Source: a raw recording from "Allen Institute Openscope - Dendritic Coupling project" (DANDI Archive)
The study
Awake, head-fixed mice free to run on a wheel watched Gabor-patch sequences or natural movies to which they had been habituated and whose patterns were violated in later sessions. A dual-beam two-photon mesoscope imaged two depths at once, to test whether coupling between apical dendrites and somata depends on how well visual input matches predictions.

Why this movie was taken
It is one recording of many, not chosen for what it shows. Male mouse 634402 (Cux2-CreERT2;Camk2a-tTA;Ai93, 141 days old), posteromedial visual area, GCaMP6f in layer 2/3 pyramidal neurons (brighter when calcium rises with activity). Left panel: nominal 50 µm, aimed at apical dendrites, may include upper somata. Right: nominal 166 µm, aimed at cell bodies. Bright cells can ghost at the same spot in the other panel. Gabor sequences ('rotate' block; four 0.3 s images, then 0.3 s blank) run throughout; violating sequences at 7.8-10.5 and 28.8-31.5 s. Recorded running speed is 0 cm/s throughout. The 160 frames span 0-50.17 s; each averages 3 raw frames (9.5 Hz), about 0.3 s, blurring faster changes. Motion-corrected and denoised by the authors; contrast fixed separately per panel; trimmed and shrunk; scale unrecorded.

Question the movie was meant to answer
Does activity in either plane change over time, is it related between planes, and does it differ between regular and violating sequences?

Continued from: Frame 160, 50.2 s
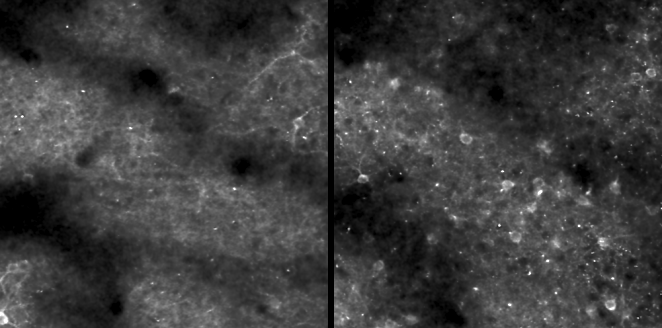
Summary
Layer 2/3 pyramidal neurons combine local and feedforward input near the soma with feedback onto apical tufts; spikes can carry calcium outward, and dendrites can also generate it locally. Here activity was sparse. Most somata and puncta stayed steadily bright, suggesting high expression or resting calcium, while small groups of cells showed transients. One deep neuron burst at 9.8 and 12.6 s, weakly at 29.3 s, and six more times between 35.3 and about 46.5 s, its thin process lighting with its soma. A neuron in the deep cluster rose with it at 9.8, 12.6-12.9, 29.3, 35.3 and 38.2 s, and a third, which peaked at 28.4 s, joined at 35.3 s. In the shallow plane, the corner multipolar cell (6.3-6.6 s) and the two-process neuron (21.5-21.8 s) each fired once, the arching branches lit at 1.9 s, and several neurites flashed briefly. Diffuse mesh rose by 3-5% for a fraction of a second in both planes, mostly without the bright puncta, so it was probably neuropil calcium; a slower 6% dip near 10-12 s included the puncta and was probably not.

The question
Largely. Activity changes over time, as above. It is related between planes: the diffuse signals move almost together (correlation 0.95), although light leaking between planes may inflate this, and a beaded shallow process brightened with the main deep neuron at 9.8, 35.3 and 38.2 s, far from its ghost. That is probably shared input. A compact deep profile rose with shallow spots at other positions at 14.2 and 40.1 s, which fits one dendrite seen at two depths, but no tuft was traced to a soma. A violation effect cannot be judged: the main neuron rose in two of four violating sequences, each time before the fourth, presumably altered, image, and most of its bursts came in regular sequences.

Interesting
1. Seven of the main neuron's ten rises peaked 0.3-0.6 s after a sequence began, more than expected by chance in a timing test (p about 0.002), and the diffuse mesh peaked at a similar phase (p about 0.01). Most onsets evoked nothing, and the 45.4 and 46.5 s bursts broke the pattern. Moderately sure of the timing, unsure of the cause. Test: align full-rate traces to every image and to pupil size over many repeats.

2. The deep profile and shallow spots that lit together twice may be an apical trunk and its tuft branches. Moderately sure they were coactive, unsure they are one cell. Test: sparse labelling and a z-stack to trace the branches.

3. A star-shaped deep profile rose at 8.8 and 10.4 s, just after each expected altered image of the first block. It stayed flat in the second block and rose at the same point of a regular sequence at 38.8 s, so it may prefer the fourth image rather than its violation. Low confidence. Test: compare altered and regular fourth images over many blocks.

